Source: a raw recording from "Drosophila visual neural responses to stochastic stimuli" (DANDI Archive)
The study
The authors alter ion channel expression in single cell types of the fly motion-detection circuit and image neurons in the optic lobe during visual stimulation. T4 (light edges) and T5 (dark edges) are direction-selective; T4 receives excitation from Mi1 and Tm3 and inhibition from Mi4 and CT1.

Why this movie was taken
It is one of many recordings across manipulations and controls, not chosen for its content. A living female fly overexpresses the potassium channel slowpoke in Tm3; GCaMP6f in T4 and T5 brightens as calcium rises. Two-photon imaging, 930 nm excitation. Left: fluorescence, fixed contrast. Right: dF/F against each pixel's 25th percentile in this clip, -70.1% (black) to +522.0% (white), dim pixels damped. The clip covers 0 to 59.69 s (raw frames 1-780 of 12762), 4 averaged per frame, about 0.31 s apart at the stated 13 Hz (the series header says 3 Hz, taken as an error). 1 px smoothing; scale not recorded; possibly rotated or mirrored. What was shown, and when, is not stored. Stripes or uniform flicker are probably stray stimulus light. Stored frames appear motion-corrected, so black margins and jumps can occur; bleaching is uncorrected.

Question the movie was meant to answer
How do T4 and T5 calcium signals behave during a visual-stimulus session when Tm3 overexpresses slowpoke?

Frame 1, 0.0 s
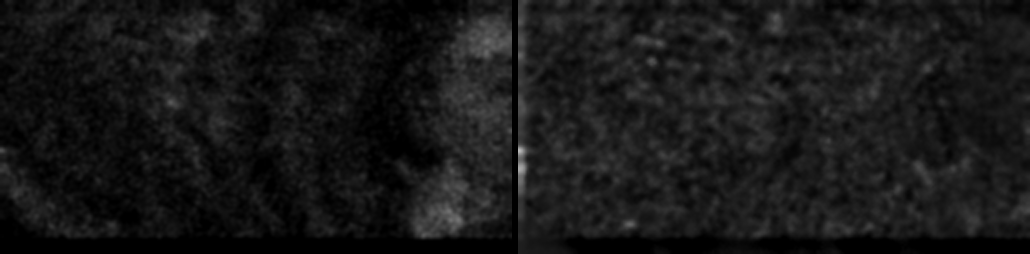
T4 and T5 neurons are the first strongly direction-selective cells of the fly's motion pathway. From other work, T4 dendrites in the medulla compare excitation from Mi1 and Tm3 with inhibition from Mi4 and CT1, while T5 dendrites in the lobula handle dark edges mainly through Tm1, Tm2, Tm4 and Tm9, with CT1 again inhibitory (PMC5435463, PMC6338461). Both send axons to the lobula plate, where subtypes a to d end in layers 1 to 4. GCaMP6f reports calcium entering these cells when they depolarise.

Slowpoke is a calcium-activated potassium channel, so extra copies in Tm3 probably repolarise that cell faster or harder, changing the strength or timing of one excitatory input to T4. T5 lacks major Tm3 input, which makes it a useful comparison, although T4 and T5 carry the same indicator and cannot be told apart here.

At present the population looks quiet, with dF/F nearly even. Four faint, roughly parallel curved bands, some barely resolved, run between a corner of thin fibres and a bright flank. T4/T5 cell bodies lie in the cortex behind the lobula plate (PMC6338461), so the flank is probably cell-body cortex and the bands lobula plate layers. I number them one to four from the fibre corner toward the flank. A curved strip in the other corner may be dendritic neuropil. Whether a stimulus is on is unknown.

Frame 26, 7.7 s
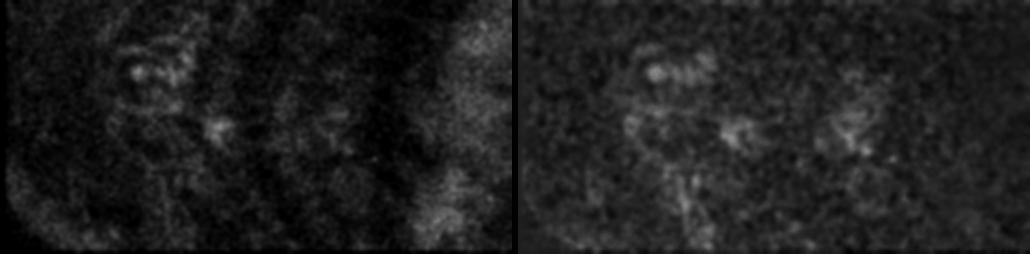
A subset of T4/T5 processes has just taken up calcium after about six seconds of near silence. At 7.1 s the dF/F map was still flat, at 7.4 s the first faint patches appeared, and by 7.7 s a beaded cluster in the broad fibre end of the first band, a compact spot in the second band, a patch in the fourth band and thin strands had all risen well above baseline. Such a fast onset fits synaptic depolarisation opening calcium channels, which GCaMP6f reports within a few hundred milliseconds.

The patchiness is informative: each T4 or T5 cell views only a small part of visual space, so a local or moving feature would probably recruit some columns and spare their neighbours. Spontaneous activity is possible, since stimulus timing is unknown. A tissue shift could contribute, but the cell-body flank barely changes while these patches rise.

If the bands are lobula plate layers, these are axon terminals with different preferred directions. T4 and T5 terminals of the same subtype share a layer, so I cannot say whether T4, whose Tm3 input is altered, or T5 is responding.

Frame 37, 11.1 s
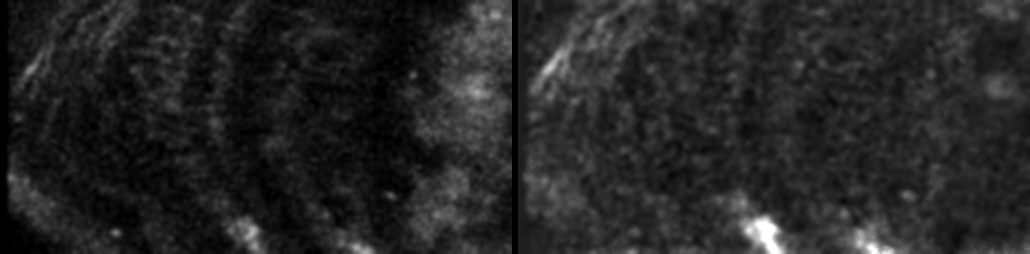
Calcium activity sweeps through the T4/T5 map as an ordered sequence, with different processes taking turns. From 8.0 s it runs along the first and fourth bands toward their fibre ends, strongest there at 8.3 to 8.9 s. By 9.2 to 9.8 s the first band has largely faded, and one cluster remains at the fibre end of the third and fourth bands. That cluster stays active for nearly two seconds before fading by 10.5 s, while processes along the way are active for about a second. From 10.8 s, and strongly at 11.1 s, fresh signals appear at the opposite, strip end of the first band and of a band nearer the flank.

Because neighbouring columns view neighbouring parts of visual space, this is probably a feature crossing the eye, followed by a second feature or another pass. The flank stays in place, so tissue drift cannot explain the sequence.

The matched positions suggest that the bands share a retinotopic axis, as lobula plate layers would. Thin fibres in the corner also light up from 9.5 s, probably axons or neurites of recruited cells. The responses show that motion-pathway drive persists, but not whether T4, T5 or both carry it.

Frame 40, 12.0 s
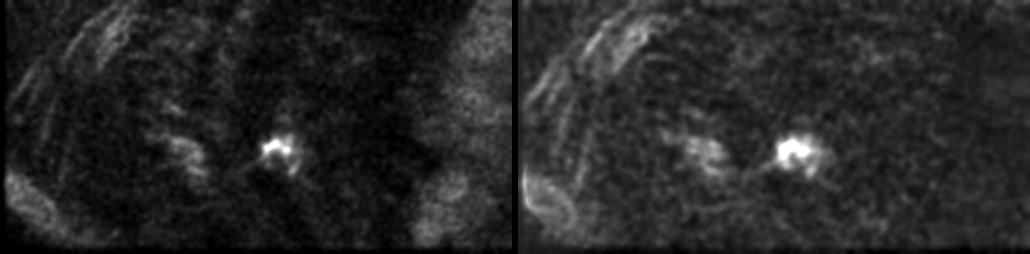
A second wave of calcium is now travelling along the first and third bands, from the strip end where it entered at 11.1 s into their middle, as successive T4/T5 columns take their turn. The first clusters fade within about 0.3 to 0.6 s while neighbours farther along rise. The earlier sweep also ended at the fibre ends, so this is probably another feature crossing the eye in the same direction, although the fourth band, active in that sweep, stays quiet along its length. The direction of motion may therefore differ in its other component.

The two bands differ in strength. At 11.1 s the first band was stronger; by 12.0 s it is weaker and the third has surged. This could reflect different preferred directions or local contrast. A faint strand reaching that strong cluster is probably a neurite of an activated cell.

The tissue also shifts slightly, so brightening in the corner fibres and curved strip may be partly movement. The wave travels much farther than that shift. Whether T4 or T5 carries it remains unresolved.

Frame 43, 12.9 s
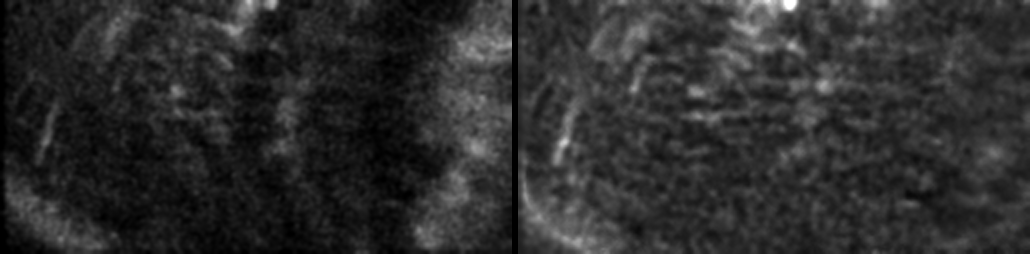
The second calcium wave is moving on toward the fibre ends of the bands while the columns it has passed shut down. In the third band, the strong cluster stays bright at 12.3 s as its neighbour rises. By 12.6 s the neighbour is the stronger of the two, and by 12.9 s both are faint. The wave has needed about 1.2 s, from 11.4 to 12.6 s, to run from the strip end past the middle of this band. New signals at the field's edge, on the second band's fibre end, build from 12.3 s and are strongest at 12.9 s. The fall within 0.6 to 0.9 s fits brief calcium entry followed by clearance, slowed by GCaMP6f's own decay.

Other flies, including a control that carries the slo transgene without a target cell, are also strongly active at 12 to 13 s. Visual drive is therefore the likeliest cause, and spontaneous activity is unlikely.

Lateral tissue shift is small, but corner fibres reduce to a short segment, so some movement in depth is possible. One part of the cell-body flank brightens while other cell bodies stay steady, probably because calcium is also entering some somata.

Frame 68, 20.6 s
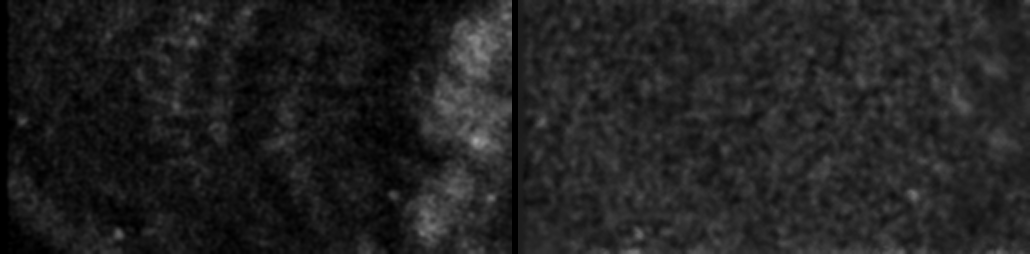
T4/T5 activity has subsided and the population is back near its resting calcium level, after two more local responses. At 13.5 to 13.8 s the middle of the third band flares again, together with a thin process at the same level in the first band, and fades by about 14.8 s. The wave had already passed these columns, so this is probably a separate response. The aligned pair suggests that both bands map the same place in visual space, and the process is probably an axon or neurite feeding one of them.

Weak traces linger until about 17 s. From 17.8 to 19.4 s the brain is visibly displaced, yet no band-like response appears, so displacement alone does not produce one. At 19.7 to 20.0 s a short stretch of the third band rises about threefold above the other bands, briefly and alone, before all is quiet at 20.6 s.

The cell-body flank behaves differently: its brightest patch peaks near 13.5 s and takes several seconds to sink back, as expected if somata clear calcium more slowly than terminals. Without matched controls, the silence cannot be credited to slowpoke in Tm3.

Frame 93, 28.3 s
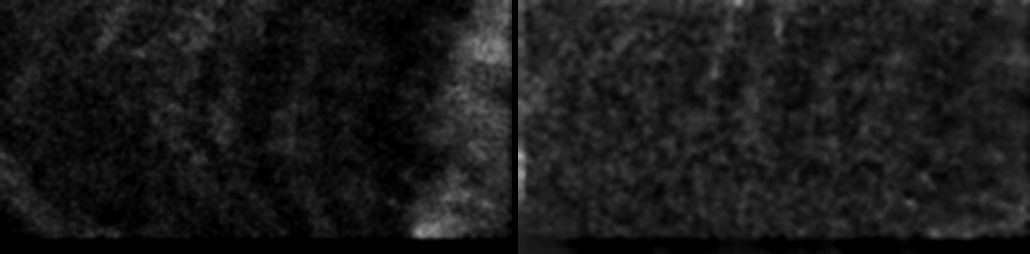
T4/T5 cells respond again after the lull, so the drive had paused rather than ended. From 21.5 s an arc-shaped cluster lights up at the fibre end of the third and fourth bands and takes about 1.5 s to fade. At 22.8 to 23.1 s a much stronger cluster appears at the opposite, strip end of the fourth band. Activity then passes in order along the bands: at 23.4 s it stands near the strip end of the first and third bands as well, by 24.0 s it has moved up the first band, and by 25.2 to 25.8 s clusters in the middle of both bands are active. They are gone by about 26.8 s. This is the same direction of travel as the wave at 11 to 12.6 s, so it is probably another feature crossing the eye. Other flies, including the transgene-only control, also respond at about 24 s, which favours visual drive.

A straight fibre beyond the bands brightens at 25.5 s, as the wave reaches the middle of the bands, and fades by 27.7 s. The brain is displaced only from 28.0 s, so the fibre is probably an axon or neurite of an active cell, although refocusing may contribute. By 28.3 s dF/F is near baseline apart from weak strands that movement could explain.

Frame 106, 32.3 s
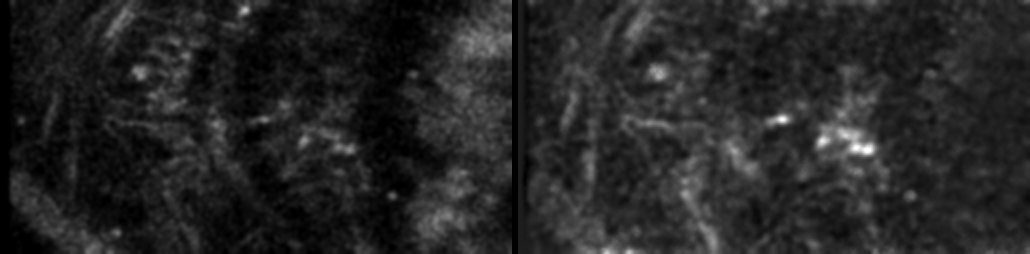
T4/T5 cells stay quiet for about three seconds, then a group of them takes up calcium within roughly 0.6 s. The dF/F map is nearly flat from 29.5 to 31.4 s, and the brain's displacement at 28.0 to 28.9 s produced no band-like response either. At 31.7 s only the corner fibres brighten. By 32.3 s a strong beaded cluster has appeared mid-way along the fourth band, with a compact spot between the second and third bands, weaker signal in the second band, and a round spot beginning to rise at the broad fibre end of the first. This fits renewed local visual drive opening calcium channels in a few neighbouring columns.

A thin strand beyond the bands lies roughly in line with the spot and cluster, possibly marking neurites that cross the layers. Another strand, near the strip end of the first band, lights up as it did at 8 s, and the active sites closely resemble that earlier episode. Such a repeat suggests that the same cells are being driven again. Many fibres sharpen together, so movement in depth may exaggerate some of these signals, but the field shows little lateral shift.

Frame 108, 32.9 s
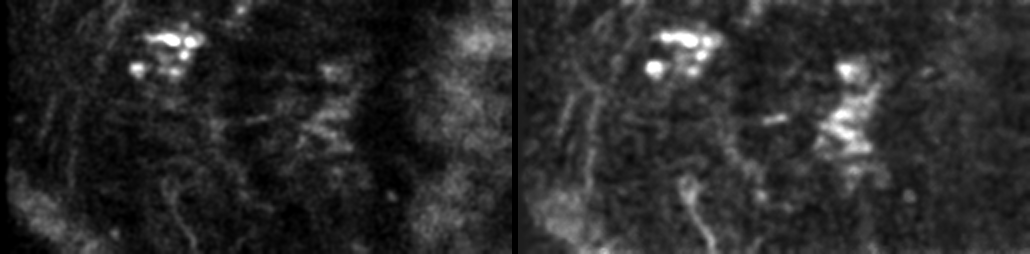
T4/T5 recruitment now spreads from the middle of the fourth band to a second, much stronger group of processes at the broad fibre end of the first band, within about 0.6 s. There, a round spot and two smaller neighbours surge by 32.6 s, and an elongated beaded row follows at 32.9 s. This staggered onset suggests neighbouring terminals depolarising in turn, probably as a visual feature reaches their receptive fields.

In the fourth band, the first compact beads lose prominence while calcium rises along the band and in a separate spot at about the level of the new group. Both bands therefore advance toward their fibre ends together, which supports a shared retinotopic axis. A shorter stretch of the second band is weakly active meanwhile, and the third is nearly silent at that level, so the layers differ in how strongly this stimulus drives them.

Focus change alone is unlikely: the new group brightens sharply while nearby fibres change little.

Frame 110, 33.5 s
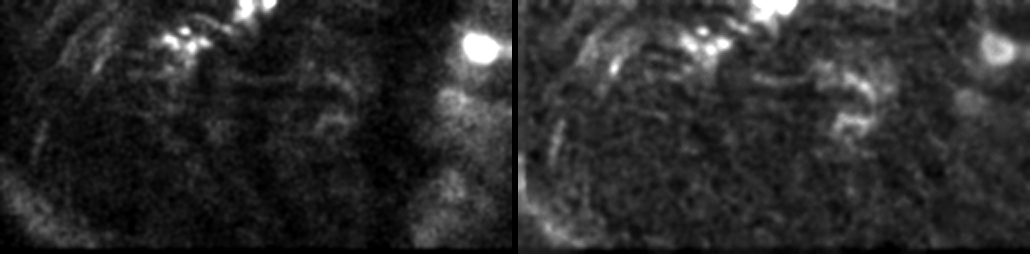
T4/T5 activity is being handed on again. At the fibre end of the first band, the round spot that surged first has faded by 33.2 s, the beaded row beside it dims by 33.5 s, and a group farther along at the field's edge, faintly active at 32.9 s, becomes very strong. The fourth band forms one broad active patch at 33.2 s, then shrinks to thin arcs, its activity lost first at the end away from the new group. Parallel shifts in both places fit a visual feature crossing neighbouring receptive fields. A slo-transgene control and other flies with the same manipulation are also active at about 34 s, which favours visual drive.

In the flank, a ring-like body appears at 33.2 s and is much brighter at 33.5 s, with a fainter one nearby. These are cell bodies, the ring reflecting GCaMP6f largely excluded from the nucleus. The brighter one begins to rise by about 32.6 s, in step with the terminals, while cell bodies farther along the flank hardly change. Calcium entry into some T4/T5 somata is therefore the best explanation, although a slight change of focus may add to it.

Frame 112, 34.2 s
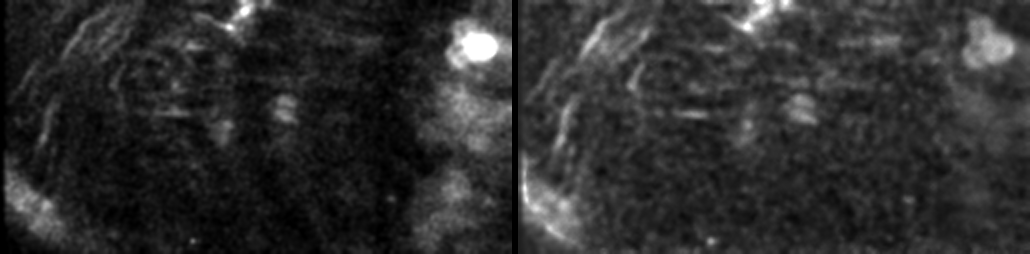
T4/T5 activity is winding down in the order it was handed on: the earlier-recruited processes clear calcium first. By 33.8 s the beaded row at the fibre end of the first band has collapsed to a diffuse patch and the arcs in the fourth band are nearly gone. The strong group at the field's edge persists, shrinking by 34.2 s to a bright spot joined to a thin process, probably its neurite. That sequence fits a feature moving past these receptive fields.

The somata do the opposite. The brightest stays at its peak, and two or three neighbours join it at 33.8 s, while cell bodies farther along the flank remain steady. Calcium probably builds up and clears more slowly in these somata than in the terminals. The brightest body is at the display's limit in fluorescence, so its dark nucleus cannot be judged at this moment.

At 34.2 s a weak two-lobed spot appears in the third band, a smaller spot in the second and a short streak in the first. These could be newly active T4/T5 processes or simply refocused ones. Corner fibres sharpen too, so some movement in depth is possible, but the lateral shift is small.

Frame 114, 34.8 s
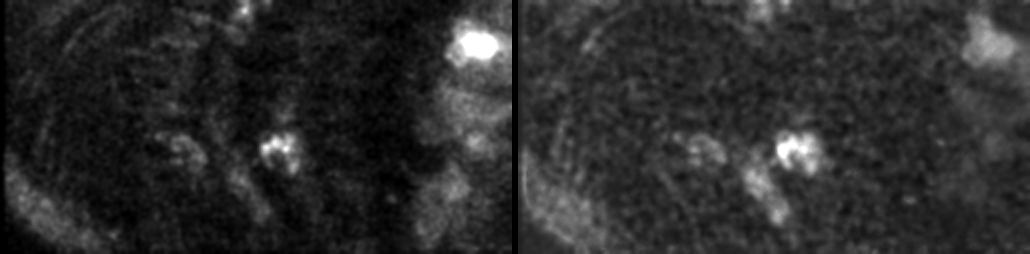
T4/T5 cells are entering a new round of calcium entry while the previous one ends. The two-lobed spot in the third band, left ambiguous at 34.2 s, now looks like the start of this response. By 34.5 s its site is still active and a second cluster has risen beside it. By 34.8 s the first has faded and the second has become an intense horseshoe. The second band follows a similar course, its weak spot giving way to an elongated row displaced the same way, and a fainter arc appears in the first band.

These parallel shifts run toward the strip ends, opposite to every earlier handover in this recording, so the direction of stimulus motion has probably changed. The cast has changed too. The waves at 11 to 12.6 s and 23 to 25.8 s ran mainly in the first and third bands and left most of the second quiet; now the second and third lead. Such a switch is what layers with different preferred directions would produce.

Corner fibres dim as the clusters surge, so focus may be shifting slightly, but uniform sharpening cannot explain the clusters.

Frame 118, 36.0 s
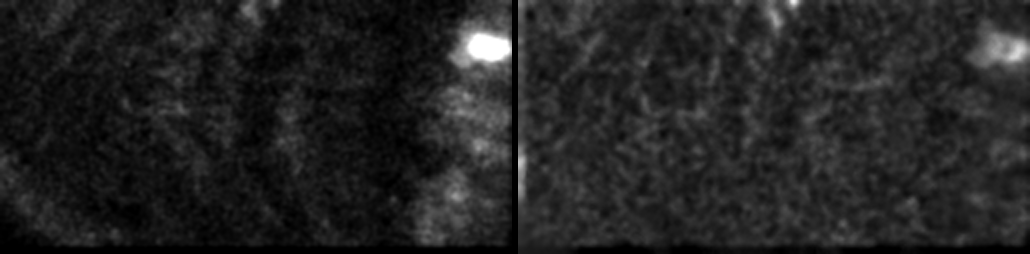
T4/T5 calcium travels on along the second and third bands and then dies away, with successive columns active for only a few tenths of a second. By 35.1 s the horseshoe has shrunk to a hook with a weak trail running along the third band, while activity in the second has moved the same way. By 35.4 s only clusters and thin strands near the strip-side edge of the field remain active. At 35.7 s just one trace is left there, and by 36.0 s dF/F is near baseline, apart from a faint spot at the opposite edge and the bright somata. From the middle of the third band to the edge the wave took about 1.2 s, as it did in the opposite direction at 11.4 to 12.6 s. This is probably a feature moving on to receptive fields represented beyond the imaged region, although it may also have stopped.

In other work, T4/T5 subtypes a to d prefer front-to-back, back-to-front, upward and downward motion (PMC6361130) and end in layers 1 to 4 (PMC6338461). The first band responded strongly to travel toward the fibre end and weakly now; the second did the reverse. They are therefore good candidates for an opposing pair of layers, such as 1 and 2. The third band responds both ways and may be tuned to another axis.

The brightest somata have lost only part of their signal, while the terminals are almost silent.

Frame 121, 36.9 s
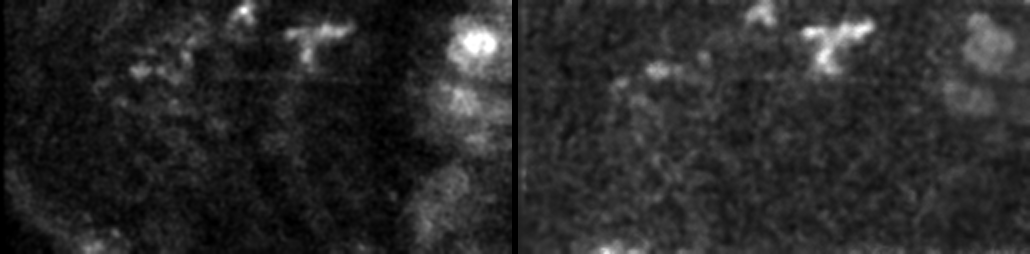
T4/T5 cells begin another calcium response after only a few tenths of a second near baseline. At 36.3 s the fibre end of the third and fourth bands shows a weak trace. By 36.6 s a branched group of processes is clearly active there, and by 36.9 s it has strengthened throughout into connected bright branches. This is probably several neighbouring arbors depolarising together, although one cell's branching arbor is possible.

A spot at the field's edge on the second band, where a faint trace remained at 36.0 s, flares by 36.6 s and then eases. The first band recruits more weakly, its thin streaks giving way to beads nearer the fibre end. A separate spot appears by the curved strip. Activity at several sites suggests renewed visual drive, but no ordered handover shows a direction yet.

The somata respond as well. The largest body, which had been declining, recovers slightly at 36.6 s, and a second body rises more than twofold from its low at 36.0 s, while those farther along the flank stay flat. The dark centre of the largest body is visible again as its signal eases, which fits an indicator kept out of the nucleus and supports calcium entry over refocusing.

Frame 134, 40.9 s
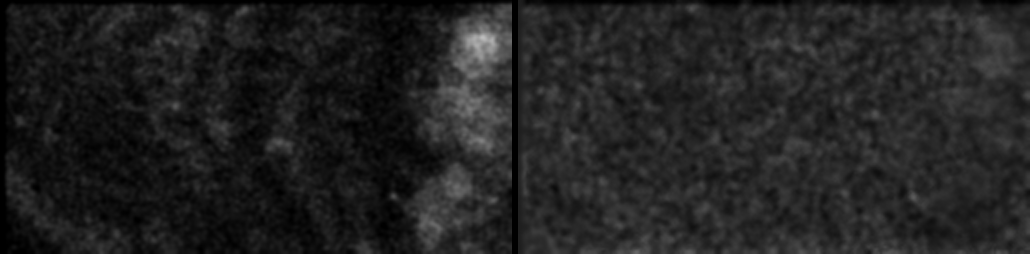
The recruited T4/T5 processes hold their calcium in place for about three seconds instead of passing it on, then return to baseline. The same branches at the fibre end of the third and fourth bands peak at 37.2 s, are still near that level at 38.2 s, and stay above half of it until about 39.4 s. They weaken from 39.7 s and are gone by 40.6 s. GCaMP6f decay alone is probably too fast to explain so long a plateau, so input to these columns probably lasted or repeated, perhaps from a slow or locally flickering feature. Prolonged spontaneous drive is also possible.

The first band lights up in thin, roughly parallel strands at 37.5 to 38.5 s, probably neurites, but loses them by 38.8 s. The site by the curved strip peaks near 37.5 s and fades more gradually.

The somata decline smoothly through all this: the brightest takes several seconds to lose more than half of its signal and is still above baseline at 40.9 s. This slow, steady fall continues through small brain shifts, which favours calcium clearance over focus.

Brief, roughly one-second responses are therefore not the rule here, but without matched controls the persistence cannot be attributed to slowpoke in Tm3.

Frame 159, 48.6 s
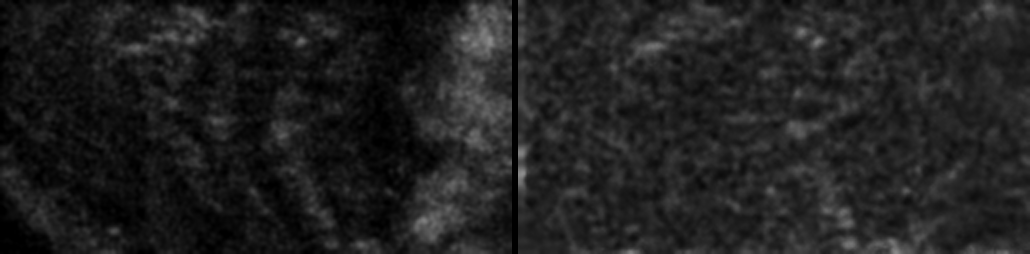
T4/T5 cells rest near baseline for about five seconds, then a new wave of calcium runs along the second and third bands while other sites stay lit in place. By 46.2 s clusters are active at the fibre ends of the first band and of the third and fourth. At 46.5 s a patch appears mid-way along the second and third bands; by 47.1 s it has moved toward the strip ends, and by 47.7 s it reaches the field's edge. The passage takes about 1.2 s and has the same direction, bands and speed as the wave at 34.2 to 35.4 s, so it is probably a second feature of that kind crossing the eye. Along its lower half, the first band, which led the opposite waves, stays quiet. Other flies, including the transgene-only control, are active at 46 to 47 s too.

The fibre-end clusters do not travel: they persist until about 48 s, so another part of visual space is driven for longer at the same time.

All sites have largely faded by 48.6 s, leaving weak signal in the third band. The straight fibre at 47.1 to 47.4 s is the one seen at 25.5 s, again lit as a wave passes, so it is probably an active neurite, though movement at 48.0 to 48.3 s blurs the end of the episode.

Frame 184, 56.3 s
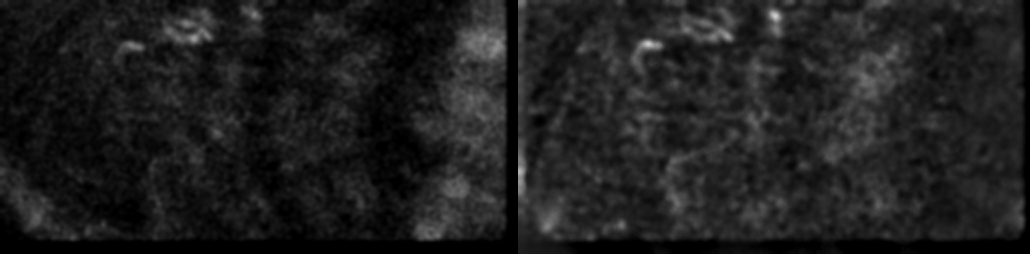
T4/T5 cells return to rest, apart from a minor response, until several sites brighten together at the end. Weak signal near the strip end of the third band lasts until about 50 s. At 50.2 to 51.1 s a small arc lights up at the fibre end of the third and fourth bands, at about the site of the 22 s arc. Straight fibres in the corner appear by 49.8 s, change shape by 51.1 s and fade by 52.3 s; the brain is displaced at 51.4 to 52.0 s, so part of that change is probably movement. At 53.8 and 55.1 s dF/F is nearly flat while the resting bands remain visible, so the indicator is present but the cells are little driven.

By 56.3 s the fibre end of the first band holds a bright beaded cluster beside an arc-shaped process, with a compact spot nearby. These are the best candidates for renewed calcium entry. A diffuse rise lies along the fourth band, and a kinked strand marks the strip side of the first band. Both lie near sites that were active at 8 and 32 s, so they may be the same cells responding again.

The brain is displaced from 55.7 to 56.6 s, so calcium entry and movement cannot be separated within these frames, and the fly's own movement could contribute to both.

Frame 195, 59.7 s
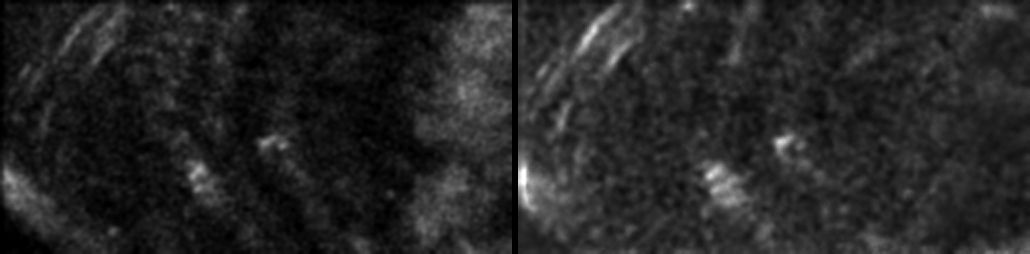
T4/T5 calcium is travelling through the map again, this time with the brain holding fairly still. The field has returned to place by 56.9 s, yet the patch in the fourth band stays active until about 57.5 s and the strand beside the first band is still lit at 56.9 to 57.2 s, so both are probably real calcium entry rather than displaced tissue. Activity then concentrates at the fibre end of the third and fourth bands at 57.8 to 58.5 s.

At 59.1 s strong clusters appear at the strip end of the first band and of a band nearer the flank. By 59.7 s those sites have faded and columns farther along the first and third bands are active, weaker but in step. The second band stays quiet, as it did in the earlier waves running this way.

The whole sequence repeats the one at 8.9 to 11.7 s almost site for site, 48 s later. Such precise repetition means that a recurring visual stimulus drives it, with the same columns answering each time. Corner fibres and the curved strip brighten in both passes too, so much of their signal probably comes from active neurites.

The T4/T5 population therefore still produces strong, ordered and reproducible responses with slowpoke overexpressed in Tm3. Without matched controls or separation of T4 from T5, the manipulation's effect remains unknown.

